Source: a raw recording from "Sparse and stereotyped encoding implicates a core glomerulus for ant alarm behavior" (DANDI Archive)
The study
The authors image calcium responses to odours in the antennal lobe, the brain's first smell centre, of living clonal raider ants (Ooceraea biroi). They ask how alarm pheromones are represented across glomeruli and how alike this is between individuals.

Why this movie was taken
It is one of many recordings, from the unilateral alarm pheromone set, in which ants were given alarm pheromones, general odorants or paraffin oil (negative control). This worker (92-99 days into adulthood) received 12% 4-methyl-3-heptanone from 2.3 to 7.3 s. GCaMP6s in olfactory sensory neuron axons brightens as calcium rises. Two-photon imaging of the right antennal lobe; up is lateral, right is anterior, though the picture may be rotated or mirrored. Left: fluorescence, dim planes brightened. Right: largest dF/F among planes against the first two volumes, black (0% or less) to white (+150%); falls are not shown. 40 volumes, about 1.2 s apart, 0 to 47.18 s; 0.385 µm per pixel. Maximum projection of 8 of 33 planes, 15 µm apart (35-140 µm deep), so depths overlap and signal between planes is missed. Sideways movement was corrected per plane, bleaching was not; movement or depth drift can cause speckle, patches or bright edges on the right.

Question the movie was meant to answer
Does fluorescence in the antennal lobe change around the odour stimulus and, if so, where, when and for how long?

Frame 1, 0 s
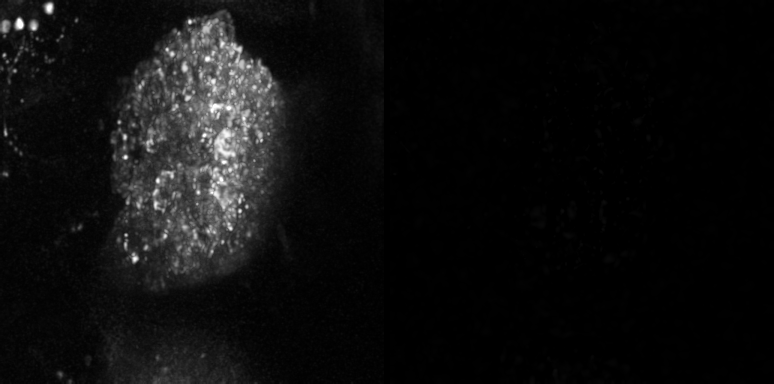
The antennal lobe is at rest here, before any odour reaches the ant. It is filled with axon endings of olfactory sensory neurons, whose cell bodies sit in the antenna. In insects, neurons sharing an odorant receptor generally converge on the same glomerulus, and clonal raider ants have about 500 glomeruli. Odour binding opens receptor-Orco cation channels; spikes then travel to the terminals, where calcium enters and GCaMP6s brightens. Projection neurons and local interneurons receive this input.

The resting indicator fills the lobe with bright puncta, probably axon varicosities and bundles. Some form curved rims around dimmer cores, as expected if sensory terminals crowd the glomerular periphery, as in other Hymenoptera. Brightness here reflects indicator level, axon density and overlapping depths as well as resting calcium, so the brightest spots need not be the most active. Beyond the lobe's posterolateral edge, a few bright round bodies and beaded processes are probably other GCaMP-expressing neurons.

The near-black dF/F map shows no appreciable rise, but this volume helps define the baseline, so it cannot exclude steady spontaneous firing. From 2.3 s, 4-methyl-3-heptanone, an alarm pheromone, will test whether calcium rises in a few glomeruli or many, and how long any response lasts.

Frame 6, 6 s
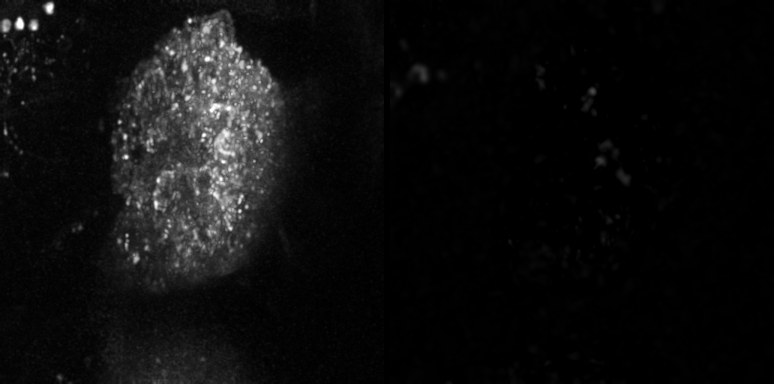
Sensory axon endings in a few small parts of the lobe's anterior half have probably begun to load calcium in response to 4-methyl-3-heptanone. dF/F is still flat at about 2.4 s, just after odour onset. One spot rises by 3.6 s, a second cluster toward medial by 4.8 s, and another just beyond it by 6 s. All remain well below +150%. Growth in the same places over successive volumes suggests activity rather than flicker, although small drift could contribute.

Neurons whose receptors bind the ketone are probably sending spike trains to their glomeruli. Odour arrival, receptor sensitivity and GCaMP6s's slow rise could all stagger onset. Most of the lobe shows no rise, so the response looks sparse, though glomeruli between planes could be missed.

Beaded processes posterolateral to the lobe, which probably belong to other neurons, also brighten, faintly at 3.6 s and strongly at 4.8 s. Several beads gain two- to threefold together while most neighbouring beads and the cell bodies keep their place without gaining, which fits a calcium rise in one neurite better than movement. The same beads brighten at the same moment in another recording of this ant with the same ketone, so a stimulus-linked event is likely, although a repeatable depth shift isn't excluded.

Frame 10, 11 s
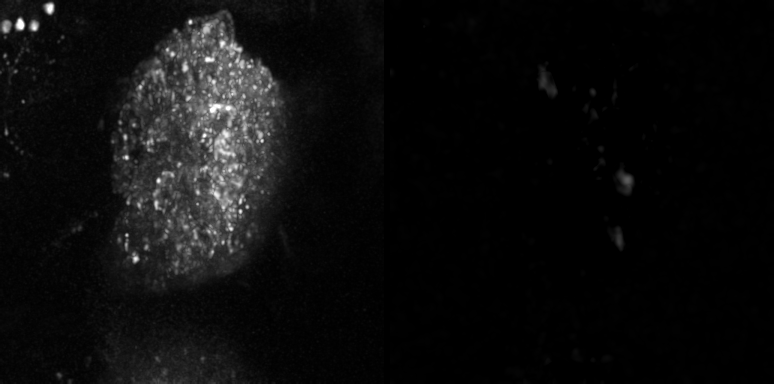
Sensory axon endings keep calcium high in three compact patches after the odour ends at 7.3 s, while their early-responding neighbours fade. One of the first anterior sites strengthens, becomes the strongest by 8 s and holds that level to 11 s. A new site medial to it appears by 8 s, and a lateral one, barely visible at 6 s, fills out and persists. This last site lies in the posterior half, so the response is wider than my earlier "anterior half", though still sparse.

These patches are about 6 to 11 µm long and 3 to 5 µm wide and hold their place, so each is probably a glomerulus, or part of one, receiving like-tuned axons. The sites between them weaken from about 8 to 11 s, so decay differs between sites. Lingering odour, slow receptor unbinding or GCaMP6s's slow decay could prolong the signal; differing receptor affinity or presynaptic inhibition might explain the uneven timing, though slow depth drift could contribute.

The beaded neurites outside the lobe go back to their starting brightness by 10 s, over about 4 to 5 s from their peak. That smooth, shared decline fits a brief calcium transient, much shorter than the response in the lobe's persistent patches.

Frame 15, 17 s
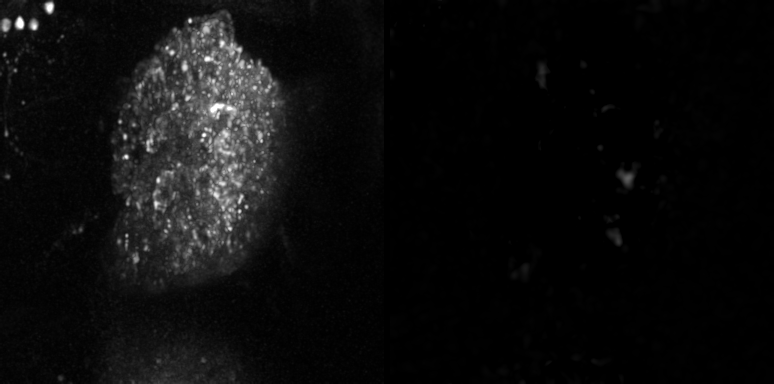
Sensory axon endings in at least two sites keep calcium raised almost 10 s after the odour ended, and the anterior one has grown further. Its dF/F rises from about +50% at 8 to 11 s to a little over +60% at 13 to 16 s before easing slightly, although the lobe as a whole is dimming. The patch medial to it weakens only slightly, while the lateral patch thins to a faint strip by 13 s and then lingers.

GCaMP6s decay alone, which I offered earlier, is now a weaker explanation, since it generally takes a few seconds at most and cannot make a signal grow. Continued spiking driven by lingering ketone or slowly deactivating receptors is more likely. Slow presynaptic calcium handling could add to it: in Drosophila, calcium in sensory axon terminals is sustained over long timescales when firing at the antenna adapts (PMC6581506), and can outlast sharply ended odour pulses (PMC5960692). Slow drift could also hold up a signal.

Other changes are less convincing as odour responses. A thin arc appears at 12 s along an already bright axon rim and weakens by 17 s, and a faint patch emerges posteromedially at 15 s where a resting bright spot has changed. Both could be late calcium, but the arc's position and shape suggest slight depth movement. Most of the lobe still shows no rise, so activity remains sparse rather than spreading.

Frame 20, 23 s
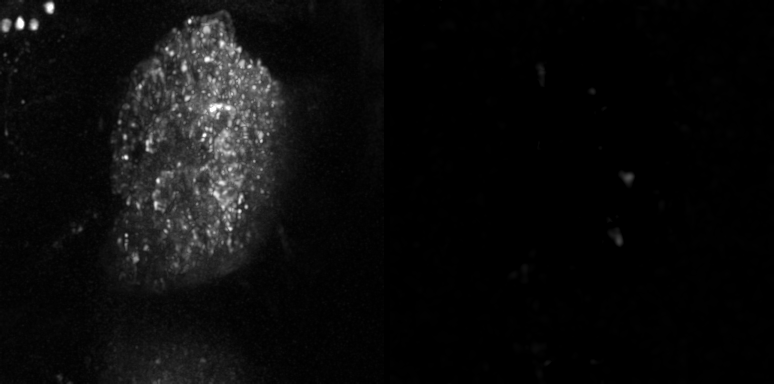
Sensory axon endings in the two persistent sites are still holding raised calcium nearly 16 s after the odour ended, but the response is slowly receding. The anterior patch stays clear in every volume and ends smaller and somewhat dimmer than at 18 s, while the patch medial to it hardly changes. The lateral strip weakens further but remains just visible. No new sustained site joins them.

Such a slow fall again points to continuing input, probably from lingering ketone or slowly deactivating receptors, with a few axon types outlasting the rest. Uncorrected bleaching could account for part of the decline, and slow depth drift could still bias the level.

The doubtful late signals don't hold up: the arc on the bright rim is essentially gone by 23 s, and the posteromedial patch fades to a trace. A thin crescent on another rim comes and goes between 18 and 22 s, which fits slight movement better than glomerular activity.

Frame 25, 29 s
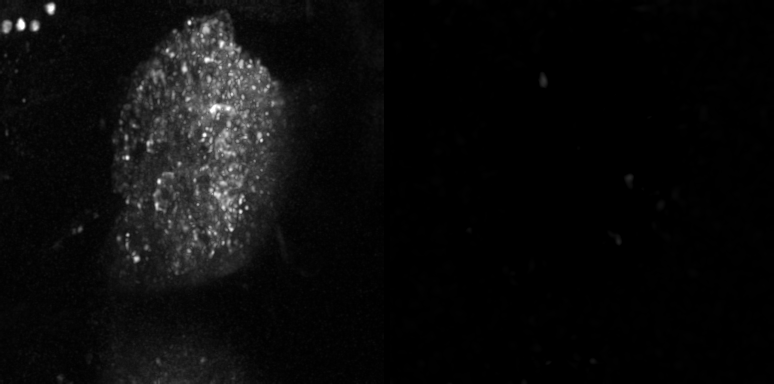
The anterior sensory axons are now losing most of their raised calcium, about 18 to 22 s after the odour ended, while at the medial site the loss is less certain. The anterior patch stays clear until about 25 s, drops to a small, dim remnant by 27 s and stays faint. The medial patch holds until 28 s and shrinks to a sliver at 29 s.

The lobe as a whole has dimmed by about a quarter since the start, probably mostly through bleaching, and this pulls dF/F down everywhere. Measured against the lobe, the anterior site still loses most of its gain, so spiking there, probably sustained by lingering ketone or slowly deactivating receptors, is likely falling off. Its fluorescence declines gradually, however, so the step in dF/F at 27 s may owe something to a small depth shift. The medial site's fluorescence remains about a third above its starting level at 29 s, so these axons may still hold calcium. Different receptor sensitivities could make the two sites end at different times.

The lateral strip doesn't follow this course: it fades, then returns as a compact spot in a slightly different place, which fits movement better than renewed firing. Faint flecks elsewhere don't develop into a new response.

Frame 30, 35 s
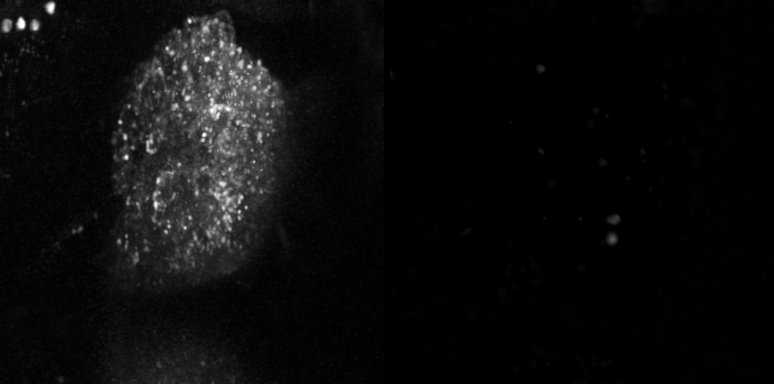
The anterior site has now essentially returned to baseline, so the strongest early odour response in this lobe seems to be ending. Its dim remnant at 30 s shrinks to a trace by 33 to 35 s, as expected once those sensory axons stop receiving drive and GCaMP6s decays. Bleaching exaggerates the fall, but the site no longer stands above the lobe's own dimming.

The medial site does not finish in the same way. Two small patches about 7 µm apart are present there from 30 s and sharpen into compact spots at 35 s, almost 28 s after the odour ended. The more medial one jumps from about +15% to +50% within one volume and sits 2 to 3 µm beside the earlier patch. Renewed or continuing spiking in these axons is possible, but depth movement is more likely: axon rims in the lobe change in completeness, beaded processes posterior to it come into view, and faint flecks appear at scattered sites at 35 s.

The lateral spot keeps changing shape and position, which still fits movement. Most of the lobe remains at baseline.

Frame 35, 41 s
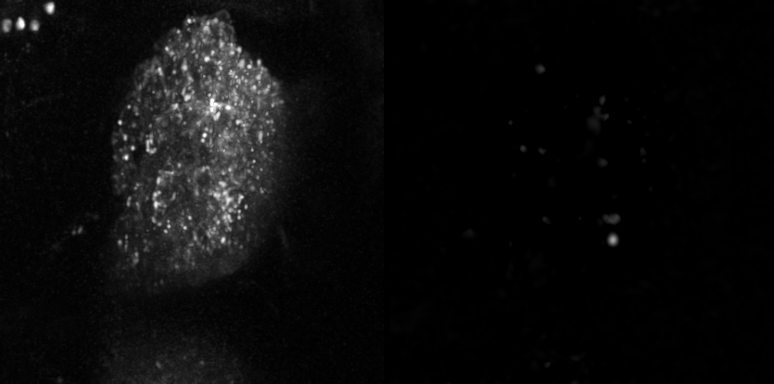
The sensory axons show no convincing new odour response, and the late signals now look more like tissue movement than continuing ketone-driven input. At the medial site, the two neighbouring spots diverge: the more medial one brightens to about +100% by 38 s and holds to 41 s, almost 34 s after the odour ended, while the other flattens into a narrow curved strip. Renewed spiking in one axon group is possible. However, the spot is now the largest change in the movie, well above the anterior site's peak, is round and only about 3.5 µm wide, and lies 2 to 3 µm beside the early medial patch. A bright axon bundle moving into the plane would produce this more readily than a glomerulus responding half a minute late.

A second signal builds from about 36 s in the lateral part of the lobe and spreads into a faint patch by 41 s. It lies over the brightest axon cluster, which changes shape from 36 s, so depth drift is the likelier cause. At 41 s flecks strengthen at several separate sites, including over the beaded processes outside the lobe, which odour-driven firing would not readily explain. Most of the lobe stays at baseline.

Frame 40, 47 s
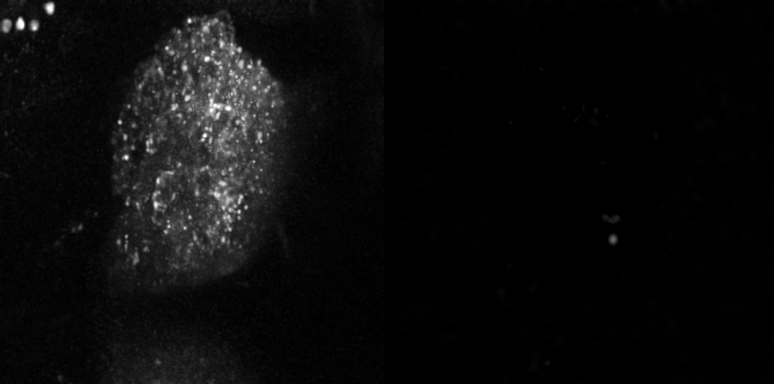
The sensory axons finish with no sustained new response to the ketone. The late flecks and the faint lateral patch persist to about 44 s, then nearly all of them collapse at 45 s, within one volume. So sudden and synchronous a loss across unrelated sites, faster than GCaMP6s usually decays, supports tissue movement rather than spiking. The lobe's whole pattern of puncta agrees: it departs furthest from its starting arrangement at 41 to 44 s and partly returns at 45 s, as if the tissue shifted and came back.

Only the medial pair remains at 47 s, both members dimmer: the compact spot and the narrow curved strip, almost 40 s after the odour ended. Because they survive the loss of the other flecks, lingering activity in a few axons stays possible, but a lasting depth offset could do the same. The lobe has by now lost over a quarter of its brightness, so weak lasting calcium elsewhere could be hidden and a black map is not proof of rest.

Overall, the convincing lobe response is sparse: a few sites the size of a glomerulus or part of one rise within seconds of odour onset, and the strongest of these, the anterior one, lasts about 20 s after the odour ends. The durations at the medial and lateral sites are unresolved.

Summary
In the clonal raider ant, odours open receptor-Orco channels in antennal sensory neurons, whose spikes let calcium into axon endings in antennal lobe glomeruli. GCaMP6s brightens as that calcium rises. The lobe was flat on dF/F at rest and at 2.4 s, just after 4-methyl-3-heptanone came on. Small anterior and medial sites rose between 3.6 and 6 s, probably as axons tuned to the ketone began firing. Beaded neurites outside the lobe brightened together at about 4.8 s and faded by 10 s. By 8 to 11 s, after the odour ended at 7.3 s, three patches about 6 to 11 µm long stood out: anterior, medial and posterolateral. Some early neighbours faded. The anterior site kept growing to a peak at about 13 to 18 s, stayed clear until about 25 s, dropped by 27 s and was near baseline by 33 to 35 s. The lateral site thinned from about 12 to 13 s but left a remnant that later changed shape, probably through movement. At the medial site the early patch weakened after 28 s; two small spots sharpened around 35 s, one reaching about +100%, and remained, dimmer, at 47 s. Most of the lobe showed no rise. Scattered late flecks collapsed together at 45 s as the lobe's pattern partly returned toward its starting arrangement, which favours tissue movement over spiking.

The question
Yes: fluorescence changes around the stimulus, but the movie answers only partly. A few sites the size of a glomerulus or part of one rise within about 1 to 6 s of onset, most clearly the anterior one, which peaks 6 to 11 s after the odour ends and lasts about 20 s after it. The 0 s frame shows the flat baseline; 11 s shows three patches, 23 s their persistence and 35 s the anterior site's loss. The medial and lateral durations are unresolved: the spots at 35 and 47 s could reflect depth movement, and the lobe loses over a quarter of its brightness, which hides weak late calcium. In a second recording of this ant with the same ketone the same three sites rise, whereas 4-methyl-3-heptanol does not clearly raise them, so they are unlikely to be chance drift. Sparse ketone responses, in only a few glomeruli, are also reported in other ants of this species (PMC11265976). With a two-volume baseline, gaps between planes and no oil control here, glomerular identity and odour specificity remain unproven.

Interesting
1. The anterior response far outlasts the odour and even grows after it ends, which GCaMP6s decay alone cannot explain. Lingering ketone, slow receptor deactivation or sustained presynaptic calcium, known from fly sensory axons (PMC6581506), could cause it. I am fairly confident in the persistence, less in its cause. Antennal recordings with a photoionization detector tracking the odour would separate these.

2. Sites differ in timing: some early neighbours fade by 11 s while the anterior patch strengthens. Receptor affinity or presynaptic inhibition could set these courses. Confidence is low to moderate, given drift. Repeated trials, a concentration series and GABA receptor blockers, with a second, calcium-insensitive marker, would test it.

3. Beaded neurites beyond the lobe's posterolateral edge, near several bright round bodies, brighten two- to threefold at 4.8 s while most neighbouring beads do not, and recover by 10 s. The same beads do this at the same time in the second ketone recording of this ant, but not with 4-methyl-3-heptanol. They could be other neurons expressing the indicator, perhaps ectopically, that are excited by the odour. I am moderately confident that this is stimulus-linked calcium, but unsure of the cells' identity; a reflex movement at odour onset isn't excluded. Oil controls, antibody staining, single-cell tracing and finer depth sampling would test it.

